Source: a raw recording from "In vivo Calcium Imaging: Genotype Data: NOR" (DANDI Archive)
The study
Male mice of an HIV-1 Tat transgenic line, a model of how this viral protein affects the brain, were imaged with a head-mounted one-photon nVista miniscope during novel object recognition (NOR) sessions. The collection compares neuronal calcium activity in Tat(+) mice and Tat(-) controls, without drug treatment.

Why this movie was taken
It is one recording of many, from a Tat(-) control (Animal#2, 99 days old). The excerpt begins about 2 min into the session and was not chosen for what it shows. Left: fluorescence, fixed contrast, gamma 0.8. Right: the same field as dF/F with diffuse background removed, from each pixel's 35th percentile in this clip (black) to +18.0% (white); a neuron shows as a bright spot when its calcium rises, but vessel and lens edges can flicker with movement. The 200 frames are about 0.3 s apart (0 to 59.64 s), each averaging 3 raw frames taken at about 10 Hz, so faster changes are blurred. Pixels were binned 3x3 and rigid motion corrected (largest shift 1.5 px); bleaching was not corrected. Brain region, indicator, spatial scale and object-contact times are not given, and the picture may be rotated or mirrored.

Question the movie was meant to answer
Which spots in the field change in calcium signal during this minute, when, and how are their changes related in time?

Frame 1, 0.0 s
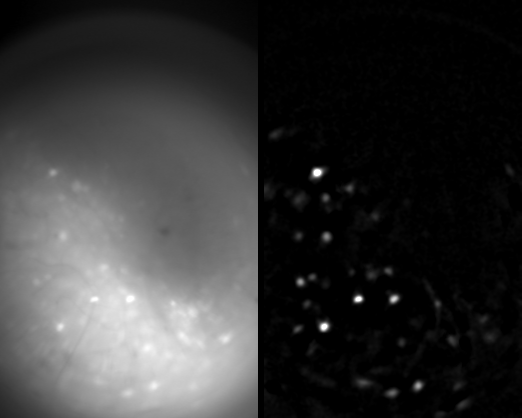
Neurons in this freely exploring Tat(-) mouse carry a calcium indicator. When a neuron fires, voltage-gated calcium channels open, calcium enters the soma and the indicator brightens; pumps and exchangers then clear the calcium more slowly. With GCaMP6 in mouse cortex the signal typically falls by half in about 0.1 to 2 s [PMC4177405], but the indicator here is not named, so how long brightness outlasts firing must be judged from the cells themselves. The miniscope follows many cells at once during object exploration, and this control shows how such a population behaves without Tat. This minute can reveal which cells are active and whether they fire together, but object contacts are not marked.

The population is already partly active: four compact, soma-like spots stand well above their own baselines, one near the tissue's upper margin and three deeper in the bright territory, while a dozen or more neighbours are weaker. Many others are silent, so activity is sparse. One frame cannot tell rising from decaying calcium, and the strongest spots sit at the display limit. Active spots are nearly absent from the dim region, where cells may be unlabelled, out of focus or hidden. Fine vessels cross the bright tissue as dark lines. The faint curved strands in dF/F are brighter than their baseline and one carries a bead, so they are probably neuronal processes, although vessel edges remain possible.

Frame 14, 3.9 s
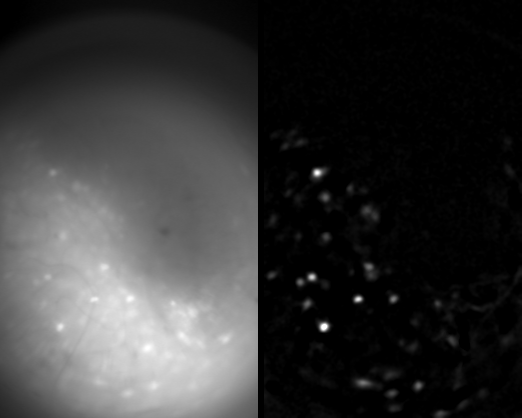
Activity is passing from some neurons to others rather than rising or falling across the whole population. Three of the four strongest cells lose calcium over these 4 s: two in the central bright tissue fade steadily, and the upper-margin neuron, whose spot looks constant only because it exceeds the display limit, falls by roughly a third in raw fluorescence. The strongest deep neuron alone stays flat, so it probably keeps firing. A weaker cell nearer the upper margin halves alongside the fastest-fading central cell, as expected when firing slows and pumps and exchangers clear calcium. In a close pair, one neuron dims while its neighbour brightens, mostly within the first 2 s. These opposite changes in adjacent cells suggest separate inputs, though they do not show that one cell inhibits the other.

From about 1.8 s, two patches along the border with the dim region brighten together. They may be small groups of cells, partly out of focus, and two similar rises do not establish coupling. The curved strand fades as a branching set lights up to one side. Both are bright lines with no matching dark edge, and the tissue stays still, so different neuronal processes filling with calcium are likelier than shifting vessel edges.

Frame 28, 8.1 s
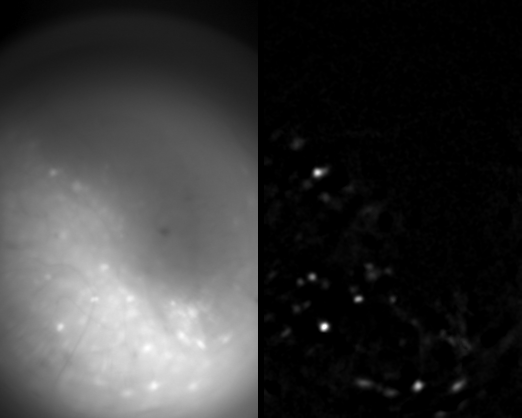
The population is quieting overall while a few neurons are newly recruited or re-engaged. Most active cells in the central bright tissue and the two border patches fade gradually over about 4 s, which suggests reduced firing and continuing calcium clearance; overall tissue brightness and vessel sharpness hold steady, so bleaching or a focus change explains little of it.

Against that decline, several widely spaced cells turn upward within about half a second. The upper-margin neuron, which had been fading, brightens again from about 5.4 s to 6.3 s and then resumes its decay, a fresh burst on top of a falling signal. A cell near the lower tissue margin, also fading until then, and an elongated neighbour rise from about the same time and are still climbing at 8.1 s, and a weak cell near the border peaks around 6 s and then wanes. This near-coincidence could reflect brief shared input, but it involves only a handful of cells. Another weak cell, beside the earlier close pair, is brighter by 4.5 s and wanes on its own schedule.

The strongest deep neuron holds a flat signal until about 5.5 s, which favours repeated firing, and then begins to lose calcium by 8.1 s.

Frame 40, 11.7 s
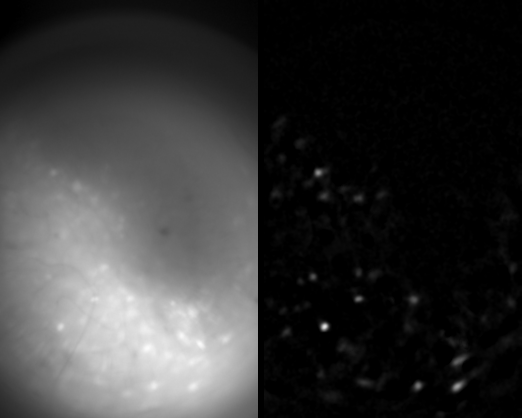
Activity keeps turning over rather than stopping. The long-active upper-margin neuron dims steadily, which suggests slowing firing and calcium clearance, and the central neuron weakens too. The strongest deep neuron still dominates but is also losing signal, by about a sixth in raw fluorescence, so its brightness now owes more to slow clearance than to continued strong firing. Weak signals emerge one after another along the border with the dim region: one by 9.9 s, another deeper along it at 10.5–11.1 s, and a third near the first by 11.7 s. A compact, soma-like spot farther along the bright tissue appears around 10.5–11.1 s and is still brightening at 11.7 s. These staggered onsets suggest that different neurons are recruited at different times.

The two lower-margin signals now diverge: the round cell fades while its elongated neighbour keeps brightening, weakening the case for lasting shared drive. A second elongated spot appears at 9.3 s, peaks by about 10.8 s and then starts to decay. That abrupt rise and slower fall looks like calcium rather than movement; the elongated shape is probably a soma stretched by the lens, since GRIN optics can be strongly astigmatic toward the side of the field [PMC12048154].

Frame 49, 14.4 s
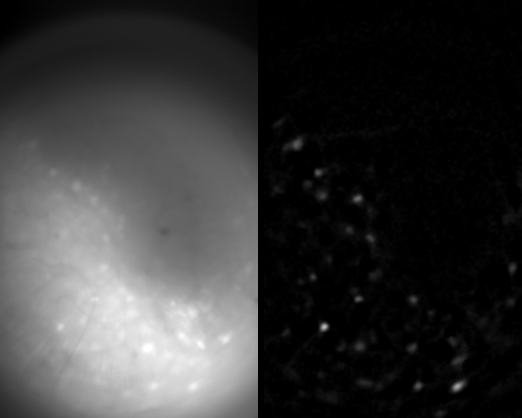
Recruitment continues along the border with the dim region while some earlier cells wind down. One border neuron, weak at 11.7 s, brightens to about 13.2–13.8 s and then begins to decay, which suggests a burst of spikes lasting a second or so. Farther up the border, a broader patch rises slowly from about 13.2 s and more sharply by 14.4 s. Two compact spots deeper along the border emerge at 13.8–14.4 s, one slightly before the other. In the lower bright tissue, a cell with a bright resting signal also rises by 14.4 s. These late onsets may reflect partly shared input, but widely spaced cells and different time courses do not establish it.

The upper-margin neuron keeps dimming, and a small central cell rises around 12.6–13.2 s and has lost nearly half its signal by 14.4 s, consistent with a brief burst. The second elongated spot decays smoothly, as calcium would, while the first is close to its peak. The strongest deep neuron remains the brightest cell although its signal continues to fall, so clearance is probably outpacing new spikes.

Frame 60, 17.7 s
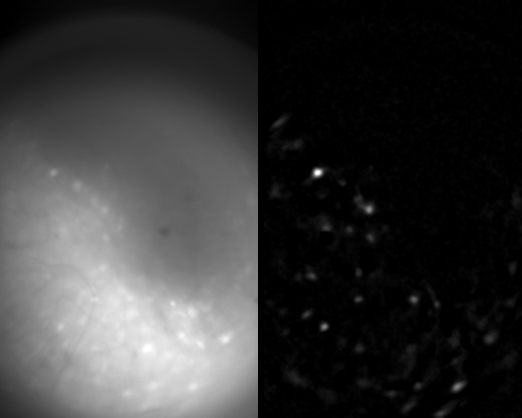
The upper-margin neuron, one of the strongest cells at the start, fires a strong new burst. Its calcium had been falling for about 10 s and is lowest near 15.9 s; it then climbs steeply through 17.7 s, more than doubling in raw fluorescence and nearly regaining its earlier level. A rise lasting more than a second suggests several spikes adding calcium faster than it is cleared, and the return of the same soma shows that a quiet cell can be re-engaged within the minute. Along the border, one neuron fades while its close neighbour brightens from about 14.4 s. This second adjacent pair with opposite changes again points to partly separate drive, without showing inhibition. A small cell between these sites brightens around 15.6–16.5 s and then wanes, like a brief burst.

The broad upper border patch and several lower cells fade. The strongest deep neuron is now down to about half its starting signal after a slow decline, while one central neuron stays active. From about 16 s a thin curved strand with a bead brightens together with an elongated cell at the lower margin. Their shared timing suggests one neuron and its process filling with calcium rather than movement.

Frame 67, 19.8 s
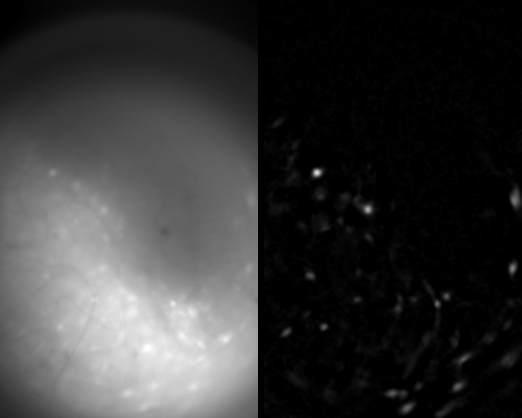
Calcium activity is shifting from the central tissue toward the border and the far rim of the field. The upper-margin neuron peaks at about 18.0 s and then loses around a fifth of its signal by 19.8 s, so its firing has probably slowed while calcium is still being cleared. The neighbour farther along the border is still climbing, consistent with continued firing.

Two spots at the rim beyond the dim region rise in sequence. The lower one climbs from 18.0 s, peaks around 18.6–19.2 s and then eases, while the upper one is still rising at 19.8 s. A sharp rise with slower decay and different timing favour separate cells, with their elongated shapes probably produced by the lens. A compact spot beside the curved strand brightens from 18.3 s as a nearby central cell fades, probably another change of active neuron. The beaded strand and the lower-margin cell strengthen together, and the strand runs down toward that cell, while fine vessels keep the same sharpness. A neuronal process filling with its soma therefore fits better than a focus shift.

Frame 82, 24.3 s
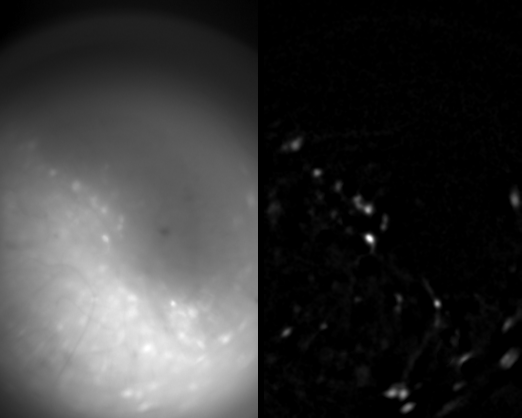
Activity is now concentrating along the border with the dim region and at the lower margin, where several neurons are recruited in sequence. The strongest border cell, deeper than the persistent neighbour, had been weakly active before; it is weak at 20.4 s, clearly rising by 21.3 s and still climbing at 24.3 s, when its soma also stands out in raw fluorescence. A ramp of about 3 s suggests continued spiking that adds calcium faster than it is cleared. The thin tail below it brightens in step with the soma, so it is probably a process of this cell.

A nearby spot appears at 21.3–22.2 s and later looks like two, while another border spot emerges only by 24.3 s. At the lower margin, one elongated cell peaks near 22 s, and the cell joined by the beaded strand, with a close neighbour, builds to about 24 s. These staggered onsets could reflect partly shared input. The earlier burst of the upper-margin neuron decays, roughly halving in 4–5 s, which is slow for spike-evoked calcium and typical of cells in this field.

The shift toward the far rim was short-lived: its lower spot fades almost completely and its upper one eases. A broad patch at the border's upper end brightens most by 24.3 s.

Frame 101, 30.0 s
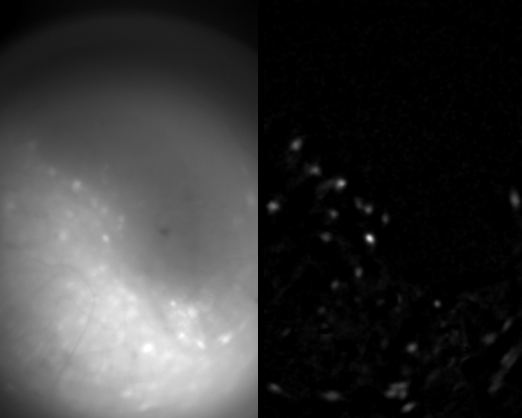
Recruitment spreads from the border into neighbouring tissue while earlier cells wind down. The strongest border neuron keeps gaining calcium until about 26.5 s and then declines, losing about a quarter of its peak by 30.0 s although the clipped display makes it look steady for longer; its spiking has probably slowed. Its thin tail dims in the same period, as a process sharing the soma's calcium would. The beaded strand and its lower-margin cell also decline together.

Higher on the border, a signal strengthens from about 24.6 s, is brightest around 28.5 s and then eases, probably a burst of spikes followed by calcium clearance. The nearby close pair gradually declines. In the bright tissue, one cell appears by 26.1 s and wanes after 27.0 s, while a deeper one builds from 25.2 s to 27–28 s and lasts longer. Another soma-like spot, farther from the border, sharpens at 29.1 s, and two more emerge by 30.0 s. One of these is the weak upper cell that faded in the first seconds of the recording, so it is being re-engaged.

These staggered onsets again argue against one synchronous event.

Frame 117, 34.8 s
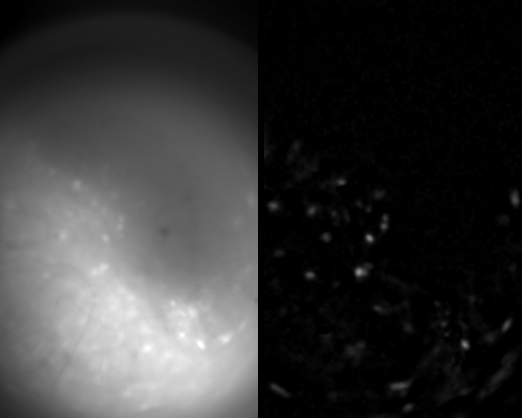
Firing is passing to new neurons along the border with the dim region and in the lower bright tissue as earlier cells wind down. The strongest border neuron dims steadily over about 5 s, probably as its spiking slows and calcium is cleared. Just beyond it, a weak cell brightens through 31.5 s, and an adjacent spot below peaks later, around 33 s. The pair then wanes together, consistent with partly shared input but also with scattered light between close somata. Nearer the upper margin, the re-engaged cell peaks around 31–32 s and eases by 34.8 s.

A cell in the lower bright tissue emerges by 30.9 s, peaks around 32.4–33.3 s and stays active, while a nearby cell fades. Its compact shape and brighter raw signal favour calcium, and the strand it borders may be a neuronal process. Deeper along the border, a cell already active since about 30 s brightens again sharply between 33.9 and 34.8 s as a close neighbour begins to rise, and another cell across the bright tissue rises too. Their joint rise is brief and small in number, so it may be partly shared input but is not a population event.

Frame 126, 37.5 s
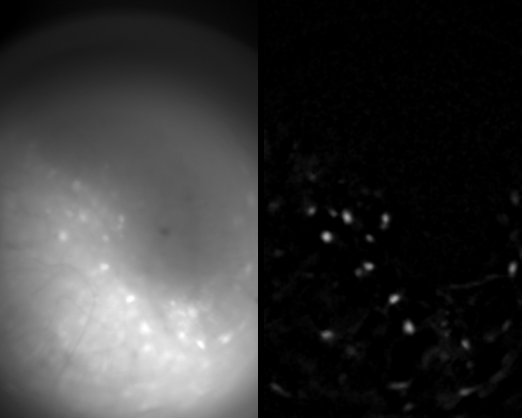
Several neurons enter a new, overlapping wave of activity while many cells active at 34.8 s wind down. In the deeper bright tissue, one soma climbs from about 34.5 s and another closer to the border from about 35.7 s; both are still bright at 37.5 s and stand out in raw fluorescence. Two cells higher up also build, one gradually from about 35.4 s and one mainly from 36.6 s. The first of these upper cells and the deeper cell closer to the border both faded together at the start of the recording and now rise within about half a second of each other, which makes partly shared input more plausible for that pair. Ramps of 1–2 s suggest repeated spikes adding calcium faster than it is cleared. Just before 37.5 s, three cells in the lower tissue also begin a very weak rise.

In the close border pair, the initially brighter neuron dims while its neighbour strengthens, so the joint rise at 34.8 s did not become lasting joint activity.

A rim spot appears at 35.4 s, peaks around 36.0–36.6 s and then eases, like a short burst. The thin strand leading toward it becomes clearer from 36.6 s and persists as the spot dims. The tissue is not shifting, so the strand is probably a process, perhaps belonging to another cell.

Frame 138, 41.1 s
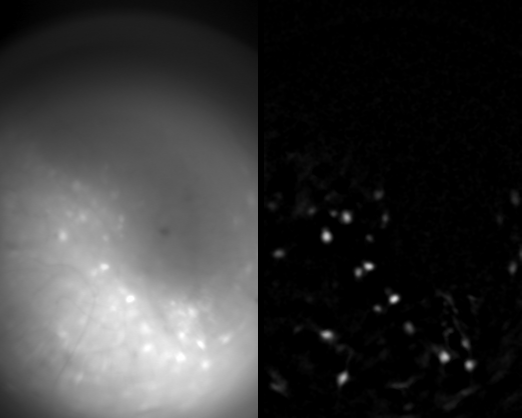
Three separated neurons in the lower bright tissue dominate the new activity as they climb together. Two lie in the cluster toward the rim and one on the opposite side. All left baseline within about half a second of one another, near 37 s, and build until 41.1 s, when their somata also stand out in raw fluorescence. Such slow, matching ramps suggest repeated spiking, perhaps with partly shared input; the distance to the third cell rules out scattered light. A beaded strand brightens gradually beside the two clustered cells on the same schedule, as processes filling with calcium along with their somata would.

The two deeper cells that rose before 37.5 s now diverge: one dims steadily while the one nearer the border climbs to about 39.3–39.9 s and then eases. Their earlier overlap therefore did not mean lasting joint drive. The upper cell that rose with the latter peaks at about the same time. Higher up, one cell fades after about 39.3 s while this one dims more slowly. In a close pair between these groups, the weaker partner strengthens from about 39.9 s as its neighbour remains active, although scattered light could exaggerate their similarity.

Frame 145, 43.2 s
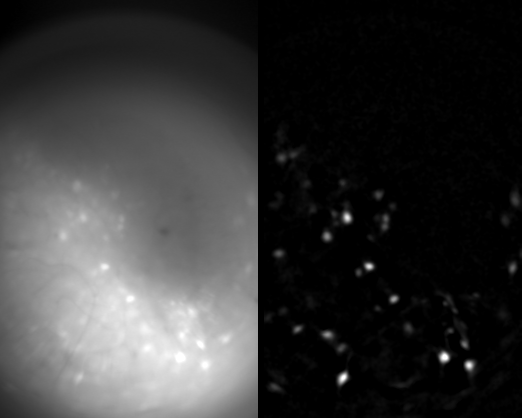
The three lower neurons recruited around 37 s keep strengthening together through 43.2 s while the border cells above them wind down. A fine line now links one clustered soma to a bead above it, and the beaded strand nearby has brightened with the pair, so their processes are probably filling too; sustained firing, perhaps with partly common input, fits these rises. The strongest border neuron and its weaker neighbour dim over the 2 s, as expected when spiking slows and calcium is cleared.

In the close pair higher up, the weaker partner fades while the other continues to rise slightly, so scattered light from its neighbour cannot account for most of its signal. Two upper cells also part: one dims steadily, while the other dips until 42.0 s and then climbs sharply by 43.2 s, probably a renewed burst. Several weak cells, some far apart, also turn upward within about a second around 41.4–42.0 s: a border spot resolves into two by 42.9 s, and spots at the upper tissue margin build. This is a cluster of small onsets rather than a population burst, but brief shared input is possible. Weak new signals flank a fading cell in the lower bright tissue from about 42.0 s.

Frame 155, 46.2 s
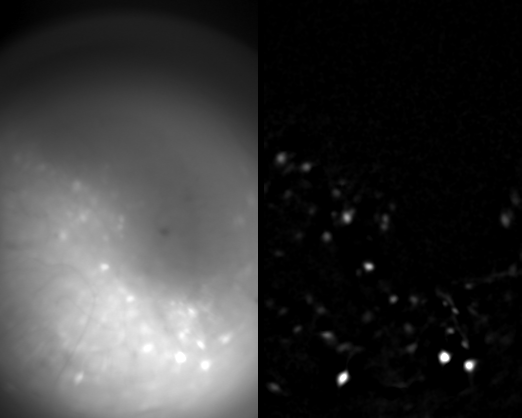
The population keeps splitting: the three lower neurons recruited around 37 s continue to gain calcium until at least 45 s, while most cells above them wind down. In the distant member, whose raw signal is not clipped, calcium rises until about 45 s and only then turns down, so spiking must have kept adding calcium for about 8 s; a single burst followed by slow clearance would not do this. The clustered pair is at the display limit, so its course is less certain. By contrast, the upper cell that rose sharply by 43.2 s starts dimming around 44.1 s and loses about a third of its signal by 46.2 s, as expected when firing slows and calcium is cleared. Its neighbour and several lower cells fade too.

New signals are weak and staggered. A spot near the upper tissue margin emerges by 45.3 s and strengthens beside a growing neighbour, which favours calcium. Beside the dimming border neuron, another spot builds gradually to 46.2 s, and one deeper in the tissue peaks around 44.7–45.3 s. At the rim, one spot brightens as the one above it fades. A long strand nearby lights up from 45.3 s together with a bead at its end, so it is probably a neuronal process.

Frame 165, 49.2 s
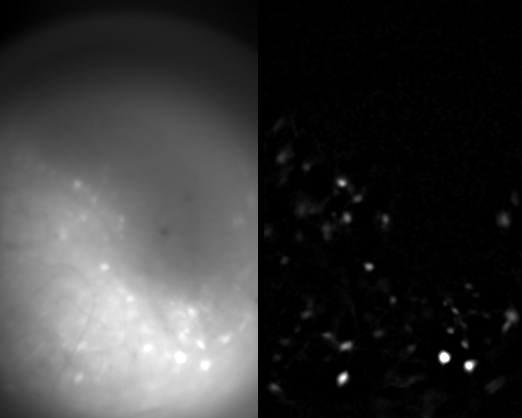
A few neurons are being newly recruited or re-engaged while most of the upper cells wind down. High on the border with the dim region, the cell that burst near 28 s becomes active again: it is clear by 47.7 s and keeps rising to 49.2 s, when its soma also stands out in raw fluorescence. A ramp of over two seconds suggests repeated spikes; a weaker neighbour joins only near the end, so any shared input did not recruit them together. In the lower bright tissue, another cell climbs steadily from about 46 s, so it too is probably firing repeatedly, while its neighbour fades.

The three lower neurons recruited around 37 s begin to part: the two clustered cells remain near the display limit, whereas the distant third loses about a fifth of its raw signal, probably as its firing slows. The strongest mid-border cell and the upper-margin spots also fade.

An elongated rim signal grows from 47.7 s as the long strand nearby weakens. Its steep, steady rise in otherwise still tissue favours calcium in a cell stretched by the lens, although part of the spread could be a process.

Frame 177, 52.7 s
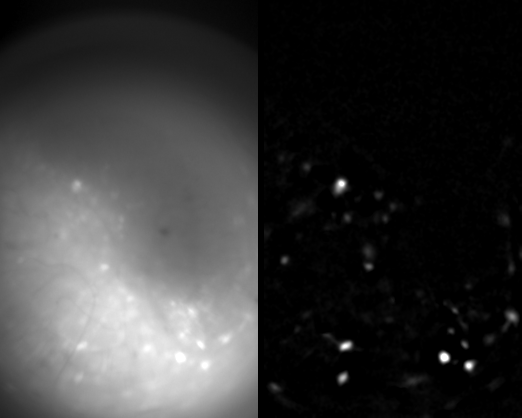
The high-border neuron re-engaged near 47 s keeps building calcium until about 51.5–52 s and dominates the upper tissue, with a first slight decline by 52.7 s. Its signal also spreads to one side, as stronger scattered light or a second, overlapping cell would produce; the side signal is still rising as the main soma levels off, which favours a second source. Its late-joining weak neighbour fades by about 51.5 s, so any shared drive was brief, while another spot farther into the dim region appears by 50.9 s and stays weak. Lower in the bright tissue, a neuron strengthens steadily through 52.7 s, in raw fluorescence too, which suggests continued spiking.

The mid-border neuron keeps dimming as a diffuse patch beside it emerges around 50.3–50.9 s and grows, possibly a deeper, out-of-focus cell. Of the three neurons recruited around 37 s, the distant one dims further, while the clustered pair stays bright, so their activity continues to separate.

At the rim, one spot fades. The elongated signal dips until about 52 s and then rises steeply again as a compact spot, like a second burst in the same cell.

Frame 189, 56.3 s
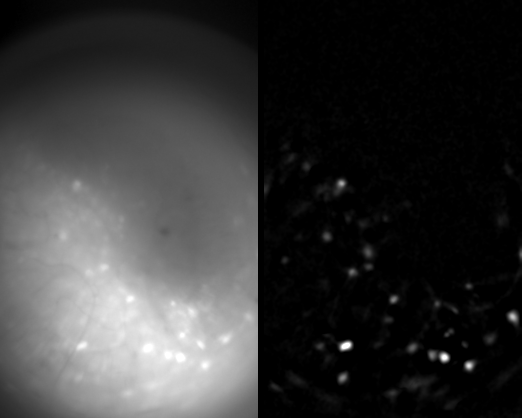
A new set of neurons is being recruited across the bright tissue as the high-border burst subsides. That neuron loses roughly a third of its raw signal by 56.3 s, probably as its spiking slows and calcium is cleared. From about 53.6–54.2 s, three separated cells begin a shallow climb: one beside the mid-border neuron and two in the lower cluster, including one touching a long-active soma. The long-active soma is beyond the display limit, so its own change is hidden, but the riser stands apart as its own spot. From about 55.1 s another border cell and one in the upper tissue brighten within a frame of each other. This pair faded together at the start and rose together before 37.5 s, so their third joint episode makes shared drive likely, though it does not show a direct connection. All five also stand out in raw fluorescence by 56.3 s.

The beaded strand brightens again with its lower-margin cell, as a process would. A small flattened spot is brightest around 54.2 s, then fades, perhaps a brief burst. The distant cell recruited around 37 s keeps dimming, whereas its lower-tissue neighbour stays strongly active. The rim spot peaks near 55 s and stays bright and compact, consistent with calcium in a cell.

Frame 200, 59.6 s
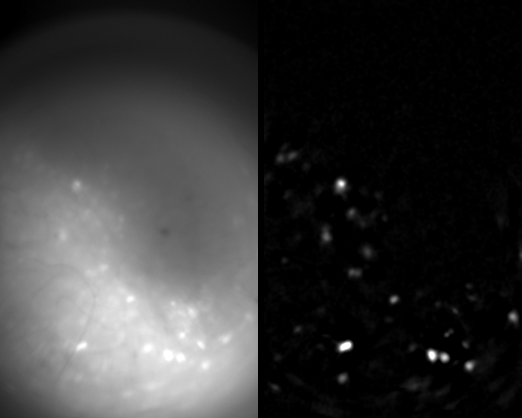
The neurons recruited between 54 and 55 s now part ways, so any shared drive was brief. In the lower cluster, one of them climbs steadily from 56.3 s to near the display limit as the long-active soma it touches dims from about 57 s. This crossover appears only in dF/F, because both cells saturate the raw image; it suggests sustained spiking in one cell and slowing firing with calcium clearance in the other, without showing inhibition. Another lower-cluster recruit loses about half its signal and the border recruit eases after about 57.5 s, while the upper cell that rose with it holds. The beaded strand fades together with its lower-margin cell.

The high-border neuron brightens again, mainly by 59.6 s, probably in a renewed burst. The patch beside it had already faded, favouring a second source over scattered light. Weak upper-margin signals emerge from 58.1 s, and a second spot joins a mid-tissue cell by 59.0 s.

Over this minute, activity passes among neurons in staggered, partly overlapping episodes. A few cells repeatedly rise together, and no population-wide burst is evident.

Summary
Each neuron's calcium indicator brightens when spikes let calcium in and dims as pumps and exchangers remove it, so spots report recent firing rather than single spikes. Signals here fall slowly, typically halving in about 3–6 s, longer than the 0.1–2 s reported for GCaMP6 in mouse cortex [PMC4177405], so a spot can stay bright well after its firing slows. Activity is sparse and keeps changing hands. Four strong neurons dominate at 0 s; three are already fading, and the most persistent is flat only until about 5.5 s before a slow decline. The upper-margin neuron re-brightens briefly near 6 s and bursts again at 16–18 s. Border cells are recruited at staggered times, including a ramp at 20–26 s. Overlapping activity follows at 35–37 s. From about 37 s three lower neurons climb together until about 45 s; the distant one then dims while the clustered pair persists longer. A high-border neuron bursts near 28 s, ramps again at 47–52 s, subsides, and brightens once more by 59.6 s. Several cells rise at 54–55 s and soon part. Long ramps probably reflect repeated spiking. Tissue movement, focus change and bleaching are too small to explain these changes, and the beaded strands are probably neuronal processes.

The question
The movie answers this largely. Compact, soma-like spots in the bright tissue and along its border change at staggered, partly overlapping times; at most about a third of the clearest spots are active at once, and no population-wide burst appears. The 0.0, 24.3, 34.8, 46.2 and 59.6 s frames show largely different sets of strong cells. The clearest shared rise is the trio, which leaves baseline within about half a second near 37 s. One upper cell and one cell near the border also fade together at the start, then rise together at 35 s and again at 55 s (correlation 0.88). A curved, beaded strand follows a lower-margin cell through three episodes (0.95), as a process of that cell would. Smaller groups of onsets near 5.5 and 41.7 s are no denser than chance would readily give. Onset order is visible only to within about 0.3 s for clear risers, and less well for weak ones. Correlation does not prove shared input, and behaviour cannot be linked because contacts are unmarked.

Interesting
1. Adjacent neurons often change in opposite directions, most clearly in the lower cluster at 56–59.6 s. This could mean separate inputs or local competition. I am fairly sure of the crossover, but not of inhibition. Demixed traces from the whole session, then stimulation of one cell while recording its neighbour, would test it.

2. Signals decay unusually slowly. This could be firing that tails off, a slow or strongly buffering indicator, or slow calcium handling. I am sure of the slow decay, and fairly sure that rises lasting up to 8 s in the lower trio need continued spiking. Simultaneous electrophysiology and the indicator's measured decay would separate these.

3. Some cells are re-engaged, alone or with a partner: the upper-margin neuron is active at the start and bursts at 16–18 s, the high-border neuron bursts near 28, 52 and 59.6 s, and a separated pair shares its main episodes. This could reflect a recurring ensemble or response to the same place or object. I am fairly sure of the recurrence, but its meaning is a guess. Tracking cells across sessions with synchronized position and object contacts would test it.

